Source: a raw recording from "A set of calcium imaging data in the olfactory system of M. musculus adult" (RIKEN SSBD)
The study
In vivo two-photon GCaMP imaging of the adult mouse olfactory system, comparing activity during nasal airflow (natural breathing, artificial sniffing or continuous flow) and during odors at several dilutions.

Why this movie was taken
It is one trial of a series pairing odors ('Hex' or ethyl hexanoate) with periodic or continuous airflow. This one is 'Hex' (hexanoic acid or hexanal) 1:100 with periodic airflow, one artificial sniff per 0.6 s; these conditions are inferred from labels and series signals. Filmed are olfactory bulb mitral/tufted cells, probably their dendrites in glomeruli (inferred); the GCaMP variant is not recorded. Both panels show the same 509 x 24 µm strip (0.66 µm per pixel, enlarged 3x). Top: fluorescence in gray, fixed contrast, lightly smoothed. Bottom: dF/F against the 47-52 s mean, 4 µm blur: black no change, red +30%, yellow +80%, white +150% or more, blue -25%, cyan -50%. There are 207 frames, 0.106 s apart, each averaging 3 scans, covering 47.0-68.8 s of a 76 s recording. Stimulus times are not recorded; odor onset near 54 s is inferred from other sampled trials. Motion and bleaching are uncorrected and detector offset is not subtracted. The recording was not chosen for its content and may be uneventful.

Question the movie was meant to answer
Does fluorescence in the strip change with the artificial sniffs or around the inferred odor period, and if so where, when and in which direction?

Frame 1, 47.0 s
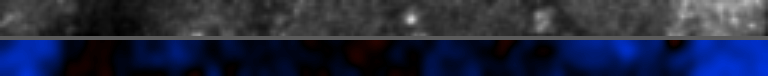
Mitral and tufted cells are the bulb's output neurons. Each normally sends a primary dendrite into one glomerulus, where axons of olfactory sensory neurons sharing one receptor type release glutamate, while periglomerular and short-axon cells shape that input by inhibition. Spikes and synaptic currents admit calcium, which GCaMP reports with a lag. Known work shows that moving air alone can entrain sensory neurons, partly through mechanosensation [PMC7378796], so sniffing without odor can drive glomeruli rhythmically. This trial tests whether 0.6 s artificial sniffs pace these dendrites, and whether the presumed odor, expected near 54 s, adds to or suppresses that rhythm.

At 47.0 s, before that inferred onset, the tissue is unevenly low in calcium. The brightly labelled neuropil at one end, probably a dendritic tuft, and the dimmer patch at the opposite end sit about 15–20% below their own 47–52 s means, and the rounded neuropil beside the tuft about 10% below, while much of the middle, including the compact bright spot (a soma or a dendrite in cross-section), is near its mean. Because that mean includes sniffing, the low patches may be glomeruli caught between sniff-driven peaks; slow drift or tissue motion could look alike, and one frame cannot show a rhythm.

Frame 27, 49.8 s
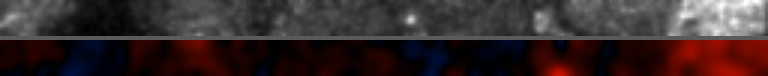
Well before the presumed odor, the glomerular dendrites are already cycling in calcium with every artificial sniff. The bright tuft swings by about 20% either side of its mean, the dimmer end by about 15–20%, the rounded neuropil by about 10% and the broad patch inward of the dimmer end by 5–10%, and all repeat every 0.6 s. Slow drift therefore cannot explain the earlier deficits. Airflow-driven sensory input is the likely cause, since sensory axons can be entrained by moving air.

The patches are not quite synchronous. The dimmer end and the rounded neuropil rise and fall together, and the tuft follows them by roughly 70 ms in each cycle: at 47.1 s those two have already recovered while the tuft is still low, and at 49.8 s the tuft remains well above its mean as they sink back to theirs. Known work shows that bulb output cells differ in sniff phase; receptor input, inhibition or cell type could set this lag.

The glomerulus in the middle and the compact spot barely change, which argues against whole-field brightness changes. The neuropil beside the spot swings weakly, reaching about 12% at 49.1 s. The spot moves far less than a cell's width with the sniffs, so tissue motion is unlikely to produce the rhythm.

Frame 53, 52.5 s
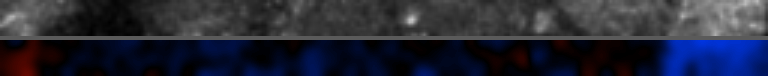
The sniff-paced rhythm in the dendrites continues unchanged before the presumed odor. The tuft, dimmer end and rounded neuropil each complete another five cycles at 0.6 s, with the same amplitudes as before, and the tuft still trails the other two by roughly 70 ms, so at 50.7 and 52.5 s it is 15% low while the dimmer end is already slightly high. Differences in receptor input or inhibition could cause this lag. In a matched trial of the same strip with steady airflow, this modulation is almost absent, so air movement, rather than heartbeat or an intrinsic rhythm, most likely drives it.

Neuropil around the compact spot joins in weakly and late. It peaks about 0.14 s after the dimmer end and reaches about 15% at 51.4 and 52.2–52.3 s, more than in earlier sniffs, so the middle is not wholly silent. The larger peaks are irregular from sniff to sniff, as might happen if a weak airflow input only sometimes brings these cells to firing.

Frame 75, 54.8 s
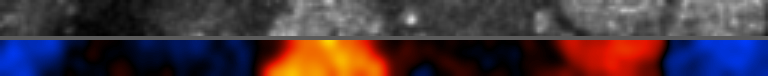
The odor has probably reached the nose: a glomerulus that had barely followed the sniffs is now strongly driven. Its dendrites, between the broad patch and the compact spot, had swung by only about 5% until 54.7 s, then within one 0.1 s frame reach about 50% above baseline, and 65% in their most active parts, by 54.8 s. The active territory is sharply bounded and about 80 µm wide, a plausible size for one glomerulus, while the compact spot hardly changes, so tissue movement is unlikely. Receptor-specific glutamate release from sensory axons would explain such local recruitment.

The rounded neuropil jumps to about 25%, more than double its usual airflow peak and at a sniff phase where it was below its mean at 53.0 s, so odor input probably now outweighs its airflow rhythm. Both ends remain just under 20% low, as in earlier troughs, so this is not yet evidence of odor-evoked inhibition.

Before this, airflow alone could occasionally drive stronger responses: at 52.7 s the neuropil beside the compact spot reached 20% and a narrow structure at the tuft's inner border 30%, for a single sniff.

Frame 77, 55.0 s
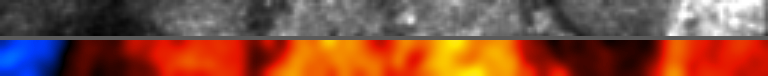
Odor-driven input is now recruiting several glomeruli in sequence rather than one. The first driven glomerulus peaks at roughly 70% above its mean at 54.9 s and is already declining at 55.0 s, while the dendritic neuropil beside the compact spot climbs from baseline to about 65% in 0.2 s. The broad patch near the dimmer end also rises, from slightly below baseline to over 35%. Sensory axons themselves deliver glutamate at different latencies in different glomeruli [PMC8059884], so receptor sensitivity could set this order, though local inhibition could also delay some outputs.

The rounded neuropil falls from about 25% to below 10%; ebbing input or periglomerular inhibition could end this burst. The bright tuft rebounds from just under 20% low to 30% high, on its usual sniff schedule but above its usual peak of about 20%, so odor probably adds a little to its airflow drive. The narrow structure at its inner border climbs to nearly 50%, more than twice its usual airflow peak, so it responds to odor more clearly than the tuft does.

The dimmer end sinks to about 25% low just when it should be rebounding, already below any pre-odor trough. That points to suppression, but one sniff cannot establish it. Stationary landmarks argue against movement.

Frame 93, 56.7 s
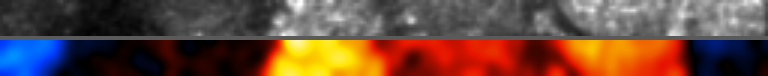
The odor response has become a paced alternation between glomeruli. The first driven glomerulus and the rounded neuropil rise nearly together around 55.6, 56.2 and 56.7 s, while the neuropil beside the compact spot peaks between them, at 55.3, 55.9 and 56.4 s. That lag of roughly a quarter of a second repeats each cycle, so the earlier sequence was probably a stable phase difference, set by receptor sensitivity or inhibition, not gradual odor arrival. In a matched steady-airflow trial the same glomeruli still burst every 0.6 s during odor, so the odor probably arrives in pulses that pace them with or without sniffs.

The glomeruli also diverge over successive pulses. The compact-spot neuropil gives the largest response in the strip, over 110% at 55.3 s, then weakens to 100% and 78%, while the rounded neuropil grows from 25% to over 50%. Glutamate release onto these dendrites can adapt in some glomeruli and facilitate in others [PMC8059884].

The dimmer end stays 24–33% low at every phase, almost without rhythm, strengthening the case for suppression; reduced sensory drive or interglomerular inhibition could cause it. The bright tuft keeps swinging by 30–40 points, but around a sinking level, from peaks of 30% to about 15%. The broad patch holds near 40% until 55.8 s with shallow modulation, then returns to baseline by 56.7 s, suggesting adaptation or delayed inhibition.

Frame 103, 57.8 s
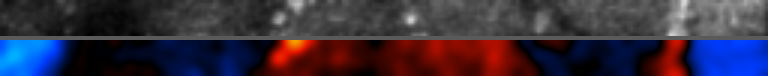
Odor drive persists in the early glomeruli while it wanes in the later one. The first driven glomerulus fires again at 57.4 s, reaching about 77%, slightly more than at 56.7 s, and falls to about 10% between bursts; the rounded neuropil matches its previous burst at just over 50% and dips just below baseline in between. The neuropil beside the compact spot still peaks after them, at about 50% near 57.1 s, but barely rises in the next cycle, to about 26% at 57.6 s. Fading odor should weaken all of them, so adaptation of that glomerulus's receptor neurons, or inhibition growing within it, is more likely.

The bright tuft keeps its airflow rhythm, from about 15% above to 23% below its mean. The dimmer end stays about 30–34% low roughly five sniffs after onset, with hardly any rebound, making selective inhibition or lost input there more likely.

The narrow bright structure between the tuft and rounded neuropil, perhaps a dendrite or cell body, also pulses with each sniff, between about 10% and 35%. Its raised level after its neighbours fall reflects a later peak and a higher floor, not calcium that fails to clear.

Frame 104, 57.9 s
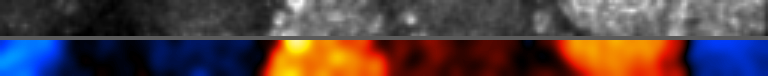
A new odor-laden sniff drives the first odor-responsive glomerulus and the rounded neuropil together, and strongly. Within one 0.1 s frame, calcium in the first climbs from about 10% to 50% above its mean, with more than 80% in a rounded structure at its edge, and the rounded neuropil jumps from slightly below baseline to over 50%. So steep and shared a rise suggests synchronized glutamate release from sensory axons, probably boosted by excitation within each glomerulus. It comes 1.2 s, or two sniffs, after their 56.7 s burst, keeping the 0.6 s pacing.

The neuropil beside the compact spot meanwhile falls from about 16% to 9%, keeping the alternation. The bright tuft stays about 20% low directly beside the surging rounded neuropil, so the two probably belong to different glomeruli; movement would not easily produce this pattern. The dimmer end also remains suppressed, a little over 30% low.

The rounded neuropil's burst equals its 56.7 s response, so neither adaptation nor odor loss has reduced its drive.

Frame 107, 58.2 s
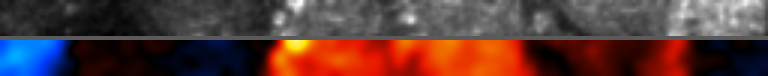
Within one artificial sniff, calcium activity passes from one set of glomeruli to the next. The rounded neuropil, already near its peak at 57.9 s, falls from over 50% to about 10% above its mean by 58.2 s. The first driven glomerulus peaks at 58.0 s, near 75%, and drops to about 35%. The neuropil beside the compact spot is flat until 58.0 s, then climbs from about 10% to 43% while the others decline. Later receptor recruitment or release from inhibition could explain this delay. The first two start together, but the rounded neuropil peaks and declines about one frame sooner, so their sensory input or local inhibition probably differs.

The bright tuft recovers from about 18% below its mean to 10% above at 58.1 s, then dips again. That places its brief peak between the early and late groups, which is simply its usual place in the airflow cycle. The peak is about half its pre-odor height, perhaps because odor-evoked inhibition or reduced drive lowers its level.

The dimmer end stays 32–34% low throughout, extending its suppression to nearly six sniffs.

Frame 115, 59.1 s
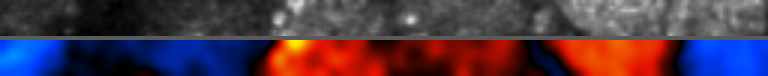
Each artificial sniff still triggers a fresh burst of odor-driven input. The rounded neuropil jumps from just below its mean at 58.3 s to about 65% at 58.5 s, its strongest response so far, and falls back just below baseline by 59.0 s. It rises again to about 40% at 59.1 s, so bursts at 57.9, 58.5 and 59.1 s keep the 0.6 s pacing. Its bursts have more than doubled since odor onset, as expected if sensory glutamate release or excitation within the glomerulus facilitates.

The first driven glomerulus climbs with it, from about 15% to 70%, but stays near that level through the next frame. A bright rounded structure at its edge peaks near 120% and remains about 50–55% high even between sniffs, perhaps a cell body whose calcium does not fully clear in one cycle.

The bright tuft again peaks weakly, near 10%, just after 58.6 s, then sinks to about 25% low. The compact-spot neuropil drops from about 45% to 20% as the early group surges, preserving the alternation.

The dimmer end stays suppressed for over seven sniffs. The broad patch drifts 10–13% below its mean, consistent with spreading inhibition or falling sensory drive.

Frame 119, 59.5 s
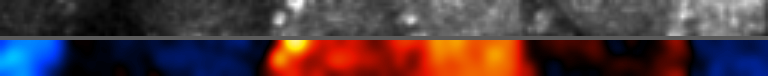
One artificial sniff again sweeps input across the glomeruli in a fixed order. The rounded neuropil, already rising at 59.1 s, peaks at about 60% above its mean at 59.2 s and sinks close to baseline by 59.5 s. The first driven glomerulus surges with it to 80%, is still above 60% at 59.3 s, then falls to about 25%. The neuropil beside the compact spot waits near 15–20% until 59.3 s, then jumps to about 50% as the others fade. This order, repeated from earlier sniffs, suggests stable differences in receptor recruitment or local inhibition.

The bright tuft climbs from a quarter low to about 10% high at 59.3 s, then slips below baseline. Its swing of about 35 points, close to its pre-odor range of roughly 40, shows that sniff drive persists, weakening the idea that inhibition strongly limits it. The dimmer end remains 30–35% low, without a comparable rebound.

The bright structure at the first glomerulus's edge rises from about 65% to 125% before dropping near 80%, so it is strongly driven by each sniff from a raised floor, not simply slow to clear calcium.

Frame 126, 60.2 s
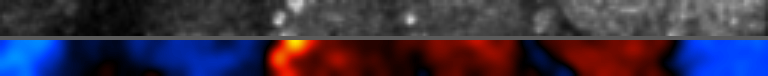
The odor-driven glomeruli go through another complete sniff cycle, led slightly by the rounded neuropil. Its calcium jumps from baseline at 59.6 s to over 60% above its mean at 59.7 s, when the first driven glomerulus has reached only 45% of a rise that peaks at 75% one frame later. The rounded neuropil has nearly halved by 59.9 s, when the bright tuft reaches 10%. The neuropil beside the compact spot follows at 60.0 s, near 36%. By 60.2 s the rounded neuropil is rising again while the others sit near their troughs. Averaged over recent sniffs, its lead over the first glomerulus is only about 40–50 ms, a difference that small gaps in receptor sensitivity or in the route of air through the nose could produce.

The rounded neuropil's surge stops at its curved edge while the gap beside it stays slightly low, as expected if sensory input is confined to one glomerulus.

The compact-spot response is clearly lower than last sniff, perhaps from adaptation, while the first glomerulus is almost unchanged. The dimmer end remains 30–35% low without rebound.

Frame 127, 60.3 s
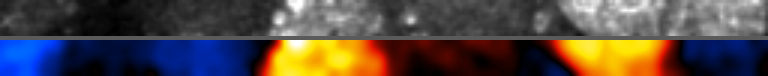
Another artificial sniff drives the early glomeruli, 0.6 s after the 59.7 s burst. Within one 0.1 s frame, calcium in the rounded neuropil climbs from about 15% to 70% above its mean, its largest response of the odor period, and the first driven glomerulus from about 10% to 65%, while the bright structure at its edge rises from nearly 60% to almost 120%. Both territories fill almost to their borders, as expected if sensory axons release glutamate throughout each glomerulus. The rounded neuropil had already begun to rise in the frame before, while the first glomerulus was still at its trough, so its slight lead holds here too.

The bright tuft has already begun recovering, from about a quarter low to within about 6% of its mean, though it will need longer than the early group to peak; its calcium rises from a lower level and by smaller steps, so a weaker input or different local inhibition could explain its lag as well as late-arriving input. The compact-spot neuropil meanwhile sinks from about 12% to 6%, keeping its opposite phase. The dimmer end barely recovers, staying just under 30% low while its neighbours surge, consistent with sustained inhibition or lost input.

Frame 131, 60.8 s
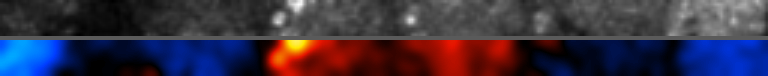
The dendrites discharge the calcium from one sniff while later-responding neuropil takes over. The rounded neuropil falls from about 70% above its mean at 60.3 s to 50% one frame later and slightly below baseline by 60.8 s. Input there is therefore brief, and GCaMP and calcium clearance keep pace with the sniff. The first driven glomerulus peaks one frame later, near 70%, and still holds about 15% at the end, so its drive or local calcium probably lasts longer.

The compact-spot neuropil climbs as those two fade, but reaches only about 20% from 60.6 s onward, below the 35–50% of the last two sniffs and far below its first response of over 110%. The early glomeruli have not weakened, so adaptation or inhibition within this glomerulus fits better than weakening odor.

The bright tuft reaches about 12% above its mean at 60.4 s, in the same frame as the first glomerulus, then sinks about 20% low, so its peak is not clearly late at this sampling. The dimmer end stays 27–34% low, with only a trace of sniff rebound.

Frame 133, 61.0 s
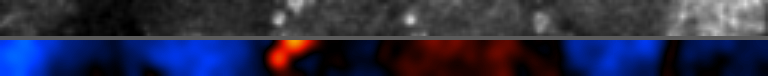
The odor has probably left the nose: the sniff due at 60.9 s fails to drive the early glomeruli. Instead of surging as at 59.7 and 60.3 s, the rounded neuropil sinks from slightly below its mean to 15% low by 61.0 s, and the first driven glomerulus falls from about 15% high to baseline. Yet the bright tuft recovers on schedule, from a quarter low at 60.9 s to within 5% of its mean at 61.0 s, so airflow input continues without the odor drive. A late burst remains possible until the next sniff is seen.

The compact-spot neuropil fades to under 10%, and the two bright structures at the first glomerulus's edge are still 30–40% high but falling fast, so their calcium lasts only slightly longer than in the dendrites around them. The broad patch deepens to almost 20% low. The rounded neuropil's dip already exceeds any airflow trough seen before odor, so lingering inhibition or exhausted sensory neurons are likelier there than an ordinary trough. The dimmer end stays about 27–30% low, so its suppression has not yet lifted.

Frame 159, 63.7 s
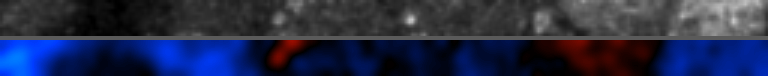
The odor drive has ended, and airflow-paced activity is returning glomerulus by glomerulus. The bright tuft never stopped: it swings every sniff, and its peaks climb from about 10% to 17%. The first driven glomerulus undershoots to about 12% low at all sniff phases before easing back, and the compact-spot neuropil settles slightly below baseline. The bright structures at the first glomerulus's edge lose most of their calcium within about 0.7 s, a little more slowly than the dendrites beside them, then keep a small excess of about 10%.

The rounded neuropil is silenced for about a second, more than 20% low and without any sniff rhythm until 62.0 s. It then rebounds past its old level, reaching 22% by 62.9 s and nearly 30% by 63.5 s, without recruiting the first glomerulus. Inhibition that outlasts the odor, or sensory neurons recovering from adaptation, would fit this pause and overshoot.

The dimmer end regains its sniff swings step by step, with peaks of 19% low at 61.6 s, 14% low at 62.2 s and almost its mean at 62.8 and 63.4 s, while its troughs stay near 28% low. This supports reversible suppression over bleaching. The broad patch falls to 24% low with no rhythm and only begins to lift, to about 18%.

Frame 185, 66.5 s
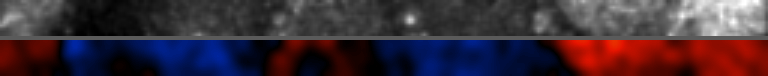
The glomerular dendrites are returning to their airflow rhythm, and the dimmer end's suppression is lifting. Its sniff peaks climb from 2% above its mean at 64.0 s to about 10% at 65.2 s and 15% at 66.4 s, while its troughs ease from 28% to 20% low, back within their pre-odor range. The low value at 63.7 s was therefore mainly a sniff trough, as suspected, and the long suppression was reversible.

The pre-odor phase order is present too: the dimmer end is already raised while the tuft is still low at 65.1 s, and already slightly low while the tuft is high at 66.0 s. The rounded neuropil swings with each sniff, from near baseline up to 27% at 64.1 s and about 20% later, so airflow drives it from a slowly settling raised level without a strong response in the first glomerulus.

That glomerulus recovers from its undershoot and drifts up, to about 11% at 66.2 s; rebound from inhibition or weak airflow input could explain this. The broad patch climbs gradually from 18% to about 10–12% low but shows almost no sniff swings, so it is regaining its resting calcium before its rhythm, as lasting inhibition or adapted sensory input would allow.

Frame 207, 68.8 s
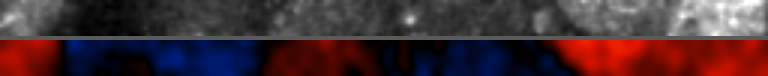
The glomerular dendrites are back in a stable airflow rhythm. Both ends and the rounded neuropil peak together again about every 0.6 s, at roughly 15–25% above their means, as at 67.7 and 68.8 s. The bright tuft drops about 20% low in each cycle and recovers each time, with its full pre-odor swing. The dimmer end again falls and recovers before the tuft, by a little under 0.1 s, and its swing has regained its pre-odor size, so both its amplitude and the earlier order are restored.

The first odor-driven glomerulus now swings weakly with the sniffs, from about 2% to 12% near 67.2 s, as compact-spot neuropil also rises slightly. This makes airflow input likelier than rebound for its rhythm, though its slightly raised floor could reflect residual excitability. It peaks about 0.2 s after the rounded neuropil, as its faint pre-odor rhythm did, whereas odor had brought the two within 50 ms. Odor therefore recruited this glomerulus earlier in the sniff than air alone does.

The broad patch ends only about 8–10% low and still without clear rhythm. It has recovered more than half of its post-odor deficit, which bleaching could not do, so fading inhibition or recovery from adaptation is likelier.

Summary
Mitral and tufted cell dendrites receive glutamate from olfactory sensory axons in receptor-specific glomeruli, while local interneurons inhibit them. From 47 to 54.7 s, calcium at both ends of the strip and in the rounded neuropil rose and fell every 0.6 s with the artificial sniffs, the bright tuft trailing by about 70 ms, while the middle stayed nearly flat. By 54.8 s, presumably when odor arrived, a previously quiet glomerulus was strongly driven, and neuropil beside the compact spot and the broad patch followed by 55.0 s. Until about 60.8 s, each cycle drove the rounded neuropil and first glomerulus nearly together, then the compact-spot neuropil about 0.25 s later. The rounded neuropil's bursts grew from 26% to 71% and the first glomerulus held at 55–80%, while the compact-spot peaks fell from 111% to 20% and the broad patch's response faded within two seconds. The tuft kept cycling, but the dimmer end fell to 25–35% below its mean and lost its rhythm. The burst due at 60.9 s did not come. The rounded neuropil went silent and low until 62.0 s, then overshot; the dimmer end regained its sniff swings from 61.6 s and its full amplitude by about 66.4 s. The broad patch dropped to 24% low and recovered slowly to about 8% low.

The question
The movie answers the question well. Fluorescence follows the sniffs: both ends, the rounded neuropil and, more weakly, the broad patch repeat every 0.6 s before odor, and a matched trial of the strip with steady airflow lacks nearly all of this rhythm. Around the inferred odor period, the first glomerulus, compact-spot neuropil and broad patch increase (54.8–55.1 s), the rounded neuropil's bursts grow, and the dimmer end decreases reversibly (from 55.0 s, recovering from 61.6 s). A second trial labelled with the same conditions repeats these directions and this order, and a trial with another odor changes their strengths, so odor is the likely cause. The steady-airflow trial also shows 0.6 s bursts during odor, so odor pulses, not airflow alone, probably pace them. Stimulus times are not recorded, and uncorrected offset probably makes amplitudes too small.

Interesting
1. The compact-spot neuropil peaked about a quarter of a second after its neighbours, and it adapted while the rounded neuropil facilitated. Receptor sensitivity, sensory adaptation or delayed inhibition could set this. I am confident of the lag and the opposite trends but not their cause. Glutamate input to mitral and tufted dendrites is known to vary in latency and to adapt or facilitate [PMC8059884]. Varying concentration, imaging glutamate and blocking GABA receptors would help separate these.

2. The dimmer end lost its sniff rebounds and sank below its pre-odor troughs while the tuft kept its swings. It also falls under steady airflow, so it loses more than the sniff pulses. This could be reduced sensory input or selective interglomerular inhibition; in other work such suppression nearly always accompanied a fall in glutamate, favouring reduced input [PMC8059884]. I am sure of the suppression but not its mechanism. Recording sensory terminals while silencing short-axon or periglomerular cells could distinguish them.

3. Effects outlasted the odor unevenly: the rounded neuropil paused for about a second and then overshot, while the broad patch swung from excitation to a deficit that took many seconds to ease. Lingering inhibition or sensory adaptation could explain both; the recovery and its absence in a trial with another odor argue against bleaching. I am confident of the observations, less so of the biology. Longer recovery periods and recordings from sensory terminals would test this.

